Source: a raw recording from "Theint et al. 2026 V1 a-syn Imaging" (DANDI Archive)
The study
Lewy body dementias involve alpha-synuclein aggregates in cortical neurons and impaired visual perception. Thy1-jRGECO1a mice were injected in primary visual cortex (V1) with alpha-synuclein pre-formed fibrils, which seed aggregates, or a control solution, and imaged awake through a cranial window over the following months.

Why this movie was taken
It is one of many recordings collected to compare spontaneous and visually evoked activity. Here awake, head-fixed mouse 285 faces a black screen 4 months after injection (session 4mpi-spont-02); the file does not say which injection it got. Two-photon imaging, upper layers of V1. Left: fluorescence of jRGECO1a, a red calcium indicator that brightens in neurons and their processes when they fire; it does not report aggregates. Right: same field, rise above each pixel's 30th percentile (dF/F), black 0% to white +84%; faint flickering grain is photon noise. Clip 0 to 59.6 s, 150 frames, 0.4 s apart, each averaging 4 raw frames (10 Hz), so brief events are blurred. It is an excerpt (raw frames 1684-2283 of 3000), rigidly aligned; motion in depth and bleaching are uncorrected. Pixels 1.1 µm. No stimulus events are recorded. Not chosen for its content; it may be uneventful.

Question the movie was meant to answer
What spontaneous activity do V1 neurons show without patterned visual input, in which cells and when?

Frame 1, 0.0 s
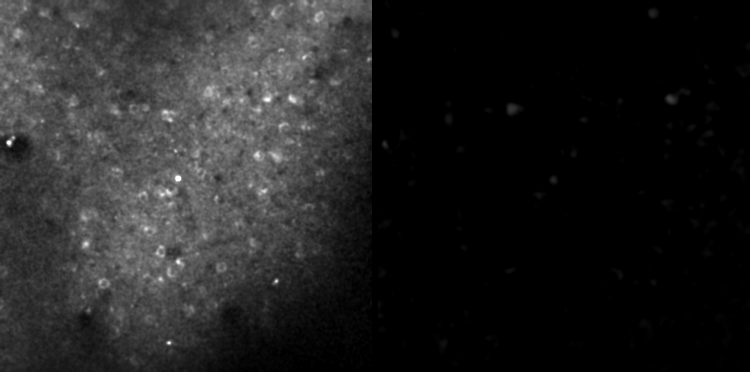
Excitatory neurons in the upper layers of V1 make up most of what is visible here, since Thy1-jRGECO1a lines express mainly in pyramidal cells [PMC6181368]. Their somata appear as rings because jRGECO1a fills the cytoplasm and is largely kept out of the nucleus. The haze between them is neuropil, the pooled signal of dendrites and axons, and the dark patches are probably blood vessels in or above the plane. When a neuron spikes, calcium enters through voltage-gated channels, binds the indicator and brightens the cell. In such mice the signal halves within about 0.11-0.18 s after a visual response [PMC6181368], so a lone spike may be lost in 0.4 s averaging while a burst should show.

With only a black screen, firing must come largely from recurrent cortical, thalamic and arousal- or movement-related input. The recording asks which cells fire and whether they fire alone or together; seeded alpha-synuclein could alter that balance, but this animal's injection is unknown.

At this moment the network is quiet: the neuropil sits about 6% below its usual low level, and only a few scattered somata rise modestly, the clearest being two well-separated cells. The very bright compact spots are probably jRGECO1a accumulated in lysosomes, as described in these lines [PMC6181368], though overfilled cells or autofluorescent material remain possible, so brightness alone does not mean firing.

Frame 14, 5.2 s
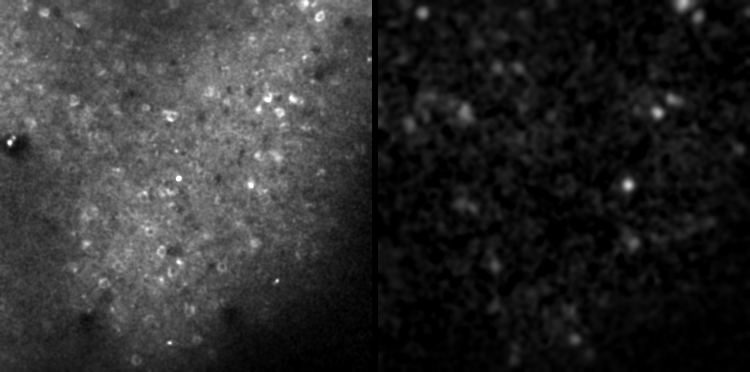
The network is firing sparsely and asynchronously: small, changing sets of neurons rise, each on its own schedule, while most somata stay near baseline. One soma brightens at 1.6 s and stays raised, with dips, through 3.6 s, far longer than a lone spike's signal should last, so it probably kept spiking. A second is active at 2.4-2.8 s, nearly silent, then strongest at 4.8 s and still bright now, so the same cell is recruited repeatedly. Another nearly doubles by 3.6 s, drops by 4.4 s and returns beside a cell that was active at the start. The strongest flare belongs to a soma in the upper left corner, which doubles its fluorescence at 4.8 s and has lost more than half of that rise now, as a brief burst should.

Several cells share 2.4 s and again 4.8-5.2 s, perhaps through weak common input, but the neuropil rises only a few percent, mostly in the upper right at 2.4 s. Neighbours often differ, which favours cell-specific synaptic drive, although movement or arousal cannot be judged.

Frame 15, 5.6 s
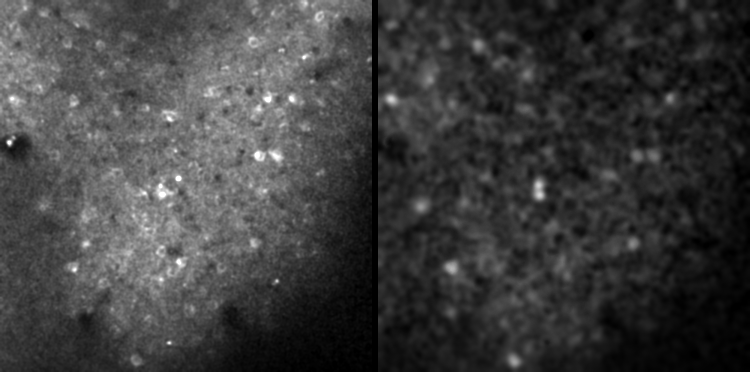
A synchronous volley now sweeps the imaged population: within 0.4 s the neuropil goes from about 5% to 16% above baseline, with a rise in every part of the field, as expected when many axons and dendrites are driven together. Resting rings keep their dark nuclei and the compact bright spots stay sharp, so the tissue has not shifted appreciably in depth and the change is mostly real activity.

Only some somata join. A touching pair of somata, or parts of one cell, rises by about half, and a soma on the lower left flank, one right of centre and scattered cells toward the edges brighten too. The brightest soma of the last frame falls to near background as the others rise, so it fired independently of the volley; with an indicator that halves in under 0.2 s, such a drop needs only that its spikes stopped. Broad synaptic input linked to arousal or movement could produce this pattern, but neither was recorded.

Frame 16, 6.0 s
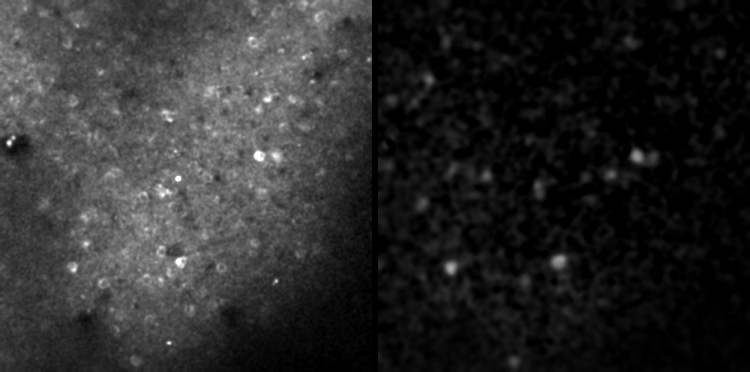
The volley ends and the population drops back to sparse activity: neuropil falls from about 15% to 3% above baseline within 0.4 s, and the touching pair fades to a weak residue while several scattered somata return toward baseline. Rings and compact spots stay as sharp as before, so the tissue has not moved noticeably. The fall suits shared input that lasted no longer than one averaged frame, because calcium signals in these mice can halve within 0.2 s.

A few neurons go against the general decline. A soma beside a dark, vessel-like gap brightens further, and one of two neighbouring somata right of centre stays raised and strengthens slightly while its partner is weaker. The ring-shaped soma on the lower left flank also keeps its rise, at just over half above baseline, while its surroundings darken, so it probably goes on spiking after the shared drive has gone.

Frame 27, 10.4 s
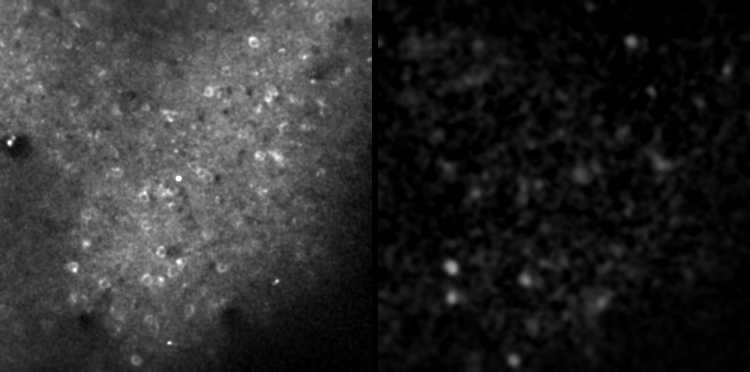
The population keeps firing in small, changing sets rather than as one event, with adjacent neurons taking turns. By 6.8 s the soma beside the vessel-like gap has faded and another, near the lower edge of the tissue, doubles its fluorescence. That one is weaker at 7.6 s, when a touching neighbour or process joins it; both last through 8.0 s and are nearly gone at 8.8 s. With this fast indicator, a decline over 2 s means spiking that tapers off rather than calcium clearing after a single burst. Across the gap, a ring-shaped soma brightens at 8.4-8.8 s while its earlier-active neighbour stays weak.

The population is almost silent at 9.2 s. Some cells then return: the flank soma, bright at 6.0 s and undetectable at 6.8 s, reappears faintly at 9.6 s and is strong now, alongside a close neighbour below it. Rings and compact spots stay sharp throughout, so these separate timings probably reflect input differing between cells. The neuropil is raised by only a few percent at 8.0-8.4 s and now, so strong shared drive is not evident.

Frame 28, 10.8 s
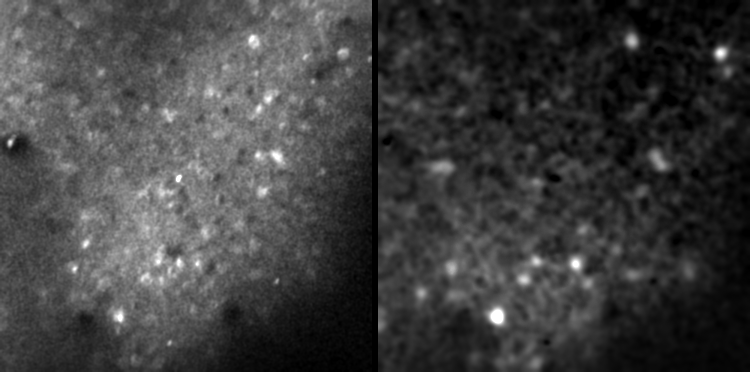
The brain has shifted out of its usual plane, perhaps because the mouse moved, so this apparent change of active cells is weak evidence of new firing. Many somata that were crisp rings at 10.4 s lose their dark nuclear centres and blur or vanish, including cells that had not been active. The compact bright spots lose about a quarter of their brightness, and a few small places fall below baseline; a calcium rise would not do that.

Against that shift, one soma near the lower edge of the tissue becomes the strongest signal, another flares near the opposite edge, and several smaller ones appear. The close pair active at 10.4 s barely stands out from its brighter surroundings. The neuropil rises broadly, by about 15% across the tissue and 27% on the lower left, as much as in the 5.6 s volley. Arousal could drive both movement and synaptic input, so some recruitment may be real, but a new plane through different cells could look the same. One soma near the upper edge stays raised in both frames, making it a better candidate for continued firing.

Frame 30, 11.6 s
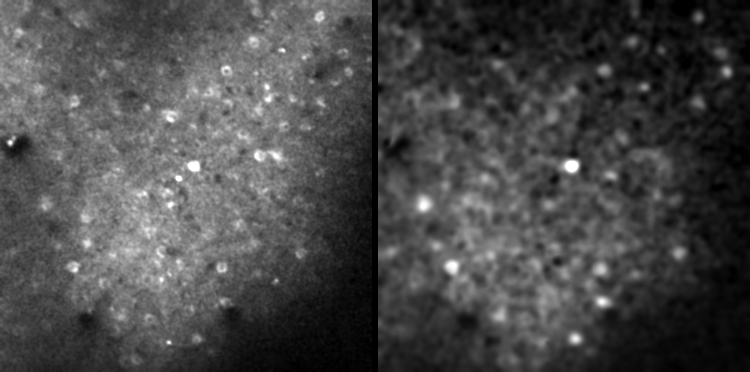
The tissue is moving back toward its usual plane while a broad rise engages the network, so many somata that seem to switch on at 11.6 s were brought into view as well as driven. Crisp rings with dark nuclei return across the field, many only weakly above baseline, and the compact spots regain about half of the brightness they lost. The lower-edge soma and one near the opposite edge stay bright through 11.2 s, then largely disappear within 0.4 s; both stood out while the tissue was displaced, so leaving focus explains that at least as well as an end to firing.

One central soma stands out: inconspicuous until 11.2 s, it doubles its fluorescence and becomes by far the strongest signal, well above the other rings that sharpened with it. That makes a burst of spikes plausible, though its return to focus could contribute.

The neuropil dips to about 9% at 11.2 s, then climbs to 23% above baseline, and 35% on the lower left, the largest rise so far. Diffuse haze should depend little on a small shift, so broad, perhaps movement-linked, synaptic input is likely. In other mice, brief fidgets recruit many excitatory cells across visual cortex [PMC9512619], but movement was not recorded here. The upper-edge soma has faded, so any activity there was brief.

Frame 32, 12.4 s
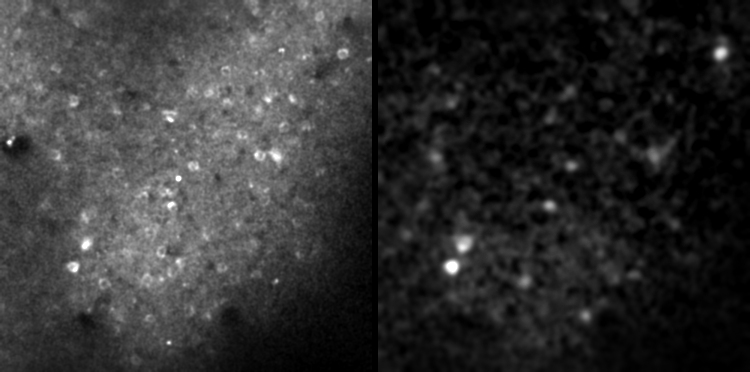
Individual neurons now fire strongly on their own schedules while the broad episode subsides. The clearest case is the soma on the lower left flank: already an in-plane cell at 11.6 s, it peaks at 12.0 s, more than doubling its fluorescence, and is still about 107% above baseline now. Because the indicator clears within a fraction of a second, that persistence means continued spiking. A close neighbour rises more slowly, faint at 12.0 s and clear by 12.4 s. They may share input or be connected, but one staggered pair cannot show that.

The central soma stays bright through 12.0 s, then halves its rise while remaining a recognisable ring, which suits real firing that is ending. The soma near the upper right edge that was bright at 10.8-11.2 s flares again.

The neuropil has fallen to 15% at 12.0 s and about 7% now, but the lower left is still raised by 12-13%, so shared drive is weakening rather than over. Fine texture has not yet returned to its usual pattern, so the plane is probably still slightly displaced and some exchange of rings may reflect that.

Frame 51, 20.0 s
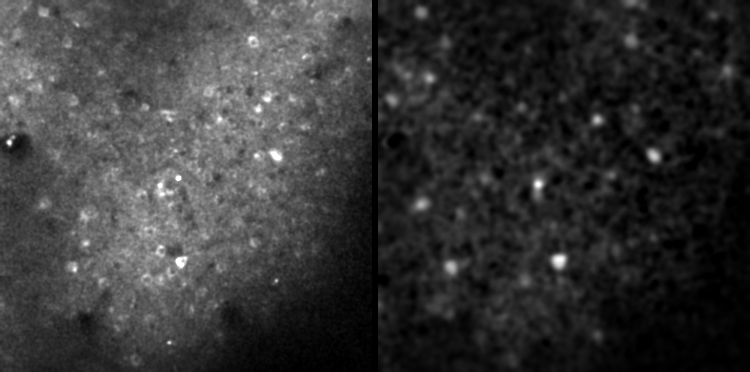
The network lets the broad episode run down and returns to sparse firing, with some neurons recruited repeatedly. Neuropil stays about 10% up until 13.6 s, nears baseline at 14.4 s, and rises again at 14.8-15.2 s, mostly on the lower left, where the flank soma doubles its fluorescence. That soma is still strong at 16.0 s, silent at 17.2 s, raised at 18.8 s, silent at 19.6 s and raised now, so its firing is intermittent. Its neighbour does not share the strong return at 14.8 s, which argues against tight coupling. Beside the vessel-like gap, one soma rises at 13.6 and 17.6 s, while another across it is weaker at 13.6 s and flares now.

The elongated bright soma right of centre has been raised by roughly 30-55% in almost every frame since 10.8 s, so it may be firing tonically, although a slightly different plane could also hold it up.

At 18.4-18.8 s the tissue shifts again: rings lose their dark nuclei and compact spots dim, so the apparent quiet at 18.8 s is partly lost focus. Sharpness has largely recovered by 20.0 s, when neuropil rises 11% alongside several somata, as shared, perhaps arousal-linked, input would produce.

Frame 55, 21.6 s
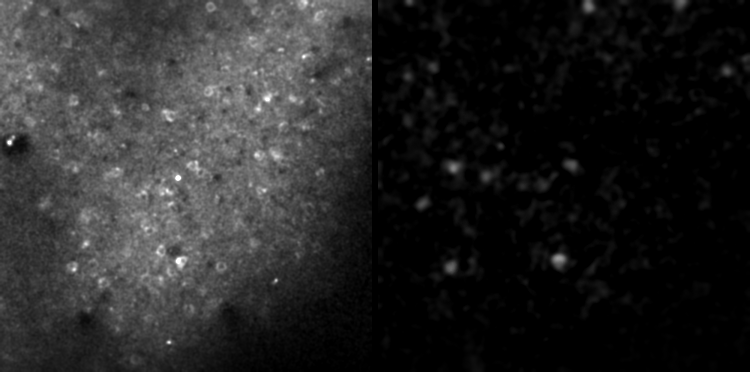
The network settles back into sparse firing: the broad neuropil rise ends by 20.4 s and, after small fluctuations, the neuropil is near baseline at 21.6 s. Many crisp somatic rings are visible now with little rise above baseline, so most neurons in this plane are probably quiet rather than merely out of view.

The flank soma stays raised in every frame and weakens only at 21.6 s, while other cells come and go. That makes it the best candidate for sustained spiking in these two seconds. The two somata flanking the vessel-like gap trade places: one dominates at 20.0 s, both are raised at 20.4 s, the partner leads at 20.8 s, and the first returns by 21.2 s. Both remain visible as cells and the compact spots hold steady, so this is probably alternating firing of close neighbours rather than a shift of focus.

The elongated bright soma right of centre loses most of its rise by 20.4 s, so its earlier brightness was not simply high resting fluorescence. Its long plateau began and ended near the two displacements of the tissue, so tonic firing and a changed plane are hard to separate.

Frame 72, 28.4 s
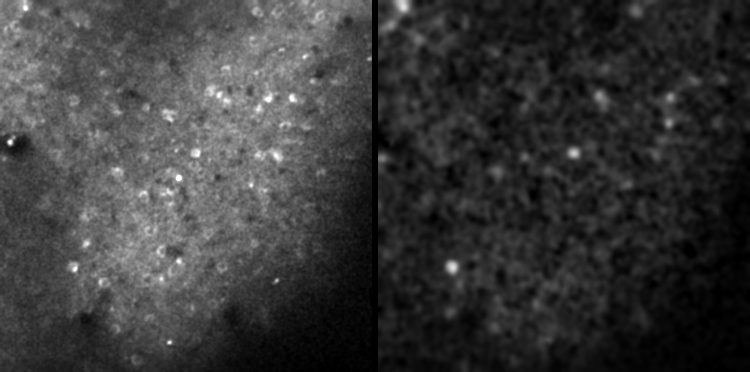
The network alternates between sparse firing and broader episodes, with one at 24.8 s and a wider one now. At 22.8 s one neuron near the lower right edge of the tissue flares, with short extensions that may be dendrites, and by 24.0 s it is gone while a different soma nearby is bright. At 23.2 s the flank soma nearly doubles while neuropil is only 2% up, so it can fire strongly without broad input. At 24.8 s several somata on the upper right side rise together with 8% more neuropil, as shared input could produce. Most are faint or gone by 26.0 s, when a central soma leads, and the population is near silent at 26.4-27.2 s.

The next episode starts locally. At 27.6 s the flank soma surges to 110% above baseline with a neighbour, and neuropil rises only on the lower left. By 28.4 s neuropil is about 13% up across the whole field while the flank soma is already weaker. Rings and compact spots stay sharp, so this is activity, and arousal-linked synaptic input is plausible. The upper-left corner brightens in both episodes. The bright central soma appears to be a neighbour of the 26.0 s cell.

The flank soma was undetectable at 24.0, 26.0 and 27.2 s, so its firing is intermittent.

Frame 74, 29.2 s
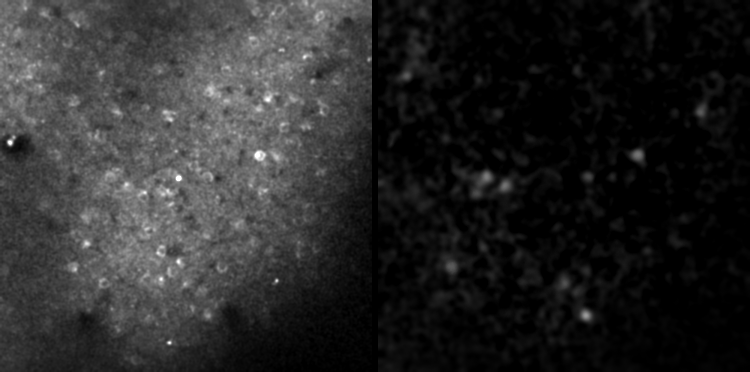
The broad episode lasts through 28.8 s and then ends abruptly, leaving a few locally active neurons. While the neuropil is still raised at 28.8 s, more scattered somata brighten and the flank soma rises again to about twice its baseline, as expected if shared, perhaps arousal-linked, input pushes some cells past threshold while most stay quiet. By 29.2 s the neuropil has fallen from 13% to near baseline and the flank soma is weak but still recognisable, so its spiking has probably stopped.

Rings and compact spots are as sharp as before, so this collapse reflects the end of activity rather than lost focus; calcium signals in these mice can halve in under 0.2 s. The central soma bright at 28.4 s had already vanished by 28.8 s, so it took part only at the start.

Some cells outlast the broad signal. A soma right of centre and one near the lower edge brighten at 28.8 s and remain raised, fitting continued spiking. Left of centre, two close somata stay raised and a third joins at 29.2 s, possibly through common local input.

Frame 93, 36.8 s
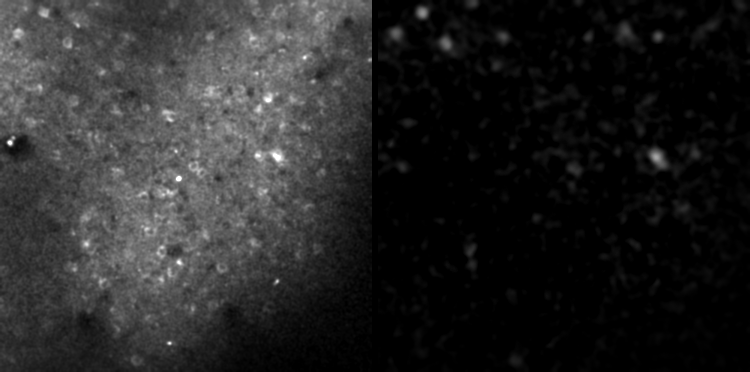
The network keeps handing activity between small sets of neurons, and few stay active for long. The trio left of centre and the lower-edge soma are nearly silent by 30.4 s, when an upper soma right of centre gives the strongest signal, then fades by 31.6 s. Another on the right side is faint at 30.4 s, strongest at 31.6 s, holds about half above baseline through 32.8 s and is gone by 33.6 s, a plateau that needs a sustained spike train. A soma in the upper-left corner is raised in most frames from 31.6 s through now, peaking at 35.6 s, so it probably fires repeatedly.

Neuropil is mildly raised across the field at 30.4-30.8 s, then in brief pulses of 7-10% on the upper right between 31.6 and 35.2 s. At 36.0 s the pattern reverses: neuropil rises 11% on the lower left and the flank soma surges to 74% above baseline, silent again now. Because rings and compact spots stay sharp, this suggests input reaching different parts of the field at different times.

Right of centre, the rounder bright soma is quiet and its elongated neighbour now dominates. Several upper-left somata also rise weakly without neuropil, fitting independent firing.

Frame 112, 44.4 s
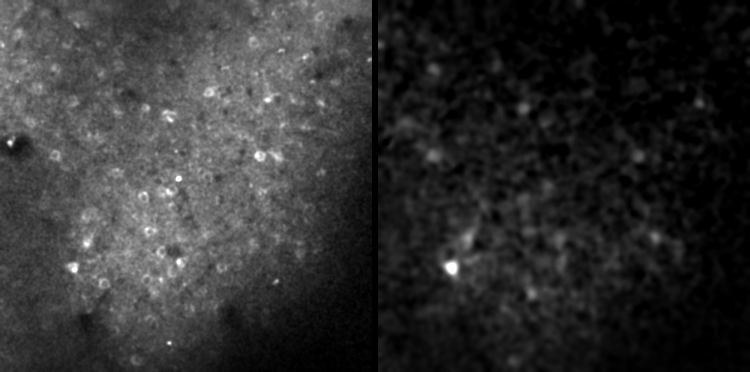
The network keeps passing activity between a few neurons, falls into its deepest quiet so far, then enters another broader episode. At 38.0 s three well-separated somata are bright. The two on the right are gone by 39.2 s, while the one near the upper edge drops fast and flickers weakly at 39.2 and 40.8 s, as separate small bursts would make it. The upper-left corner soma has also gone by 39.2 s, ending its long active period.

A soma beside the vessel-like gap fires twice, at 38.8-39.2 s and again at 40.8 s, with silence between, leaving only a weak residue at 42.0 s. The flank soma joins the first burst. The population is nearly silent at 40.4 s and for much of 42.0-44.0 s, though many rings remain visible, so most cells are really quiet. A soma left of centre interrupts this at 43.2 s and remains a crisp ring after its rise ends, which supports real firing.

At 44.0 s neuropil reaches about 10% below its usual low level, and within 0.4 s it is 7% above, mostly in the lower half, with the flank soma doubling. Shared, perhaps arousal-linked, input may push that cell past threshold. The elongated signal beside it could be a dendrite or its neighbour.

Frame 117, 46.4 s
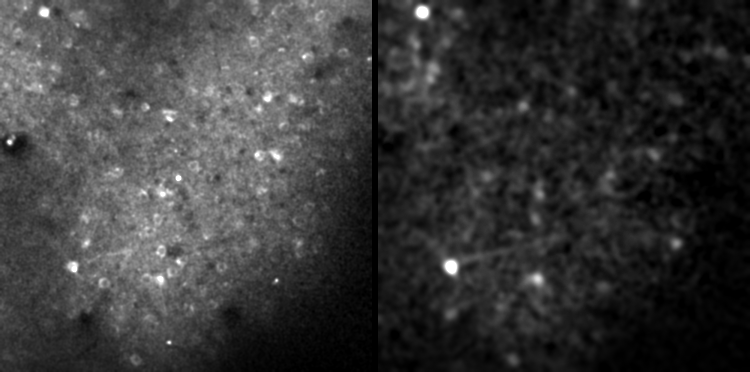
The network drops out of one broad episode and enters another, and the flank soma fires in both. At 44.8 s it is still raised as separate somata flare, including the rounder bright one right of centre. By 45.2 s neuropil and most of these cells are near baseline; at 45.6 s neuropil is flat on the lower left but about 7% up on the upper right, so weak drive has moved to another part of the field.

Between the episodes, single cells take turns. An upper-right soma builds from 45.2 s, peaks at 45.6 s and remains a visible ring as it fades; a right-side soma peaks at 46.0 s and lingers weakly, both fitting short bursts.

Now neuropil rises by 12%, most on the left side, and an upper-left corner soma surges to more than double its baseline in 0.4 s. The flank soma surges too, with a straight process running more than 100 µm toward the field's centre. This is probably its dendrite, filled with calcium by backpropagating spikes: the stretch nearest the soma also brightened in its earlier surges at 27.6 and 44.4 s. The distal part has not stood out before, so a passing neurite cannot be excluded there. The elongated signal at 44.4 s lies off this line.

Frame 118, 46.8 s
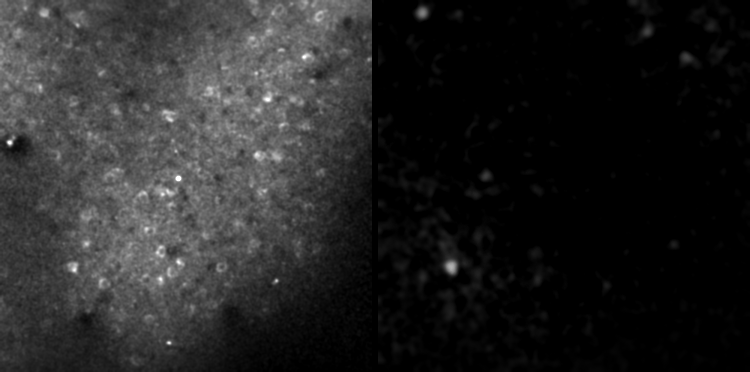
The broad episode collapses within 0.4 s, and only a few cells keep a calcium rise. Neuropil falls from 12% to at or below its baseline across most of the field, leaving weak, patchy signal mainly around the flank soma, so shared input has probably lapsed. Resting rings and compact spots stay sharp, so this is the end of activity rather than a loss of focus. The bright soma right of centre also returns to baseline.

The flank soma and the upper-left corner soma both weaken but remain raised in place, at about half their peak or less, as expected if spiking tapers off. The flank cell's long process has vanished while the plane held still. In other neurons, thin dendrites clear calcium faster than the soma because of their large surface relative to volume, which fits the dendrite reading.

A soma left of centre keeps its modest rise through the collapse, and two near the upper right edge are now weakly raised, perhaps firing independently.

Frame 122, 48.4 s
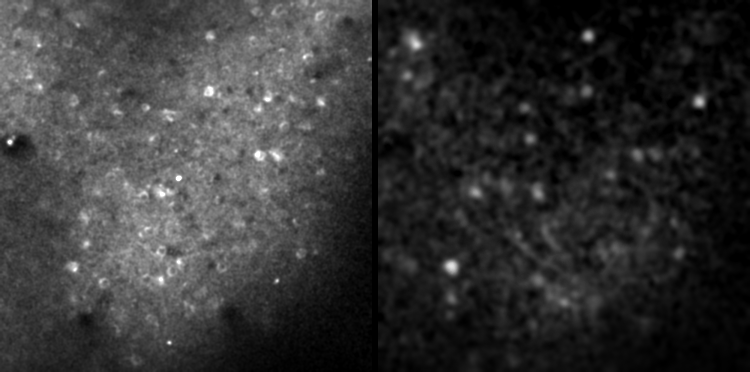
The network moves from a lull of single-cell firing into another mild broad rise. While neuropil is still low, the rounder bright soma right of centre flares at 47.2-47.6 s and then stays about a third above baseline through 48.4 s, which at this indicator's speed means continued, weaker spiking. Two lower somata flare only at 47.6 s; with rings and compact spots steady, brief spiking is the simplest reading.

From 48.0 s neuropil rises, mainly in the centre and lower half, reaching about 10% now and fitting renewed shared input. The flank soma stays raised throughout and strengthens slightly, suggesting repeated spiking rather than decay from its earlier surge. An upper-left soma appears, distinct from the corner cell, which has faded, and two others toward the upper and right edges strengthen. Left of centre, the lead passes from one soma to its close neighbour.

Thin oblique processes now show in the lower centre, with no clear parent soma. They are probably active dendrites or axons of cells outside the plane.

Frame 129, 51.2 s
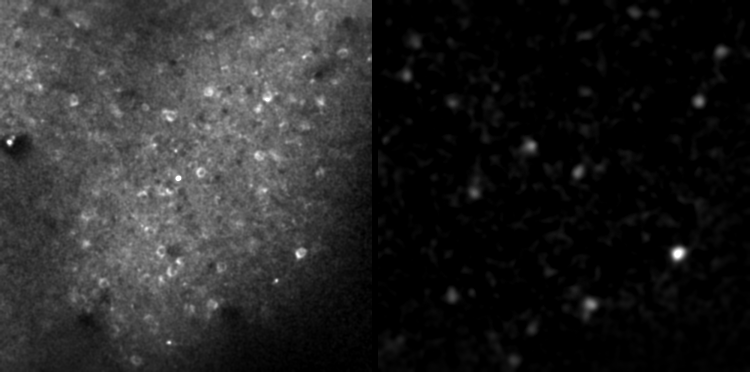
The network ends its broad episode and falls into one of its quietest states while a few neurons fire. The rounder bright soma right of centre rises to about 55% above baseline at 48.8 s, holds through 50.0 s and is still weakly raised at 50.4 s, as a sustained spike train would leave it. A ring-shaped soma in the lower left centre nearly doubles at 48.8-49.2 s and then goes quiet. The flank soma fades as these two fire, so they are not locked together.

Other somata take shorter turns: an upper-left one is strong at 48.8 and 49.6 s but not at 49.2 s, while one near the upper edge stays raised and fluctuates. The compact spots hold steady, so most of this is probably firing, though the fine texture of the field changes slightly from 48.8 to 50.0 s and a small shift cannot be excluded.

Neuropil peaks near 48.8 s at 13% and declines unevenly to baseline now, so shared drive has probably lapsed. The oblique processes vanished by 48.8 s. An upper-right soma bright at 48.4 s returns at 50.8 s, and a lower-right ring, faint then, now doubles its fluorescence without broad input.

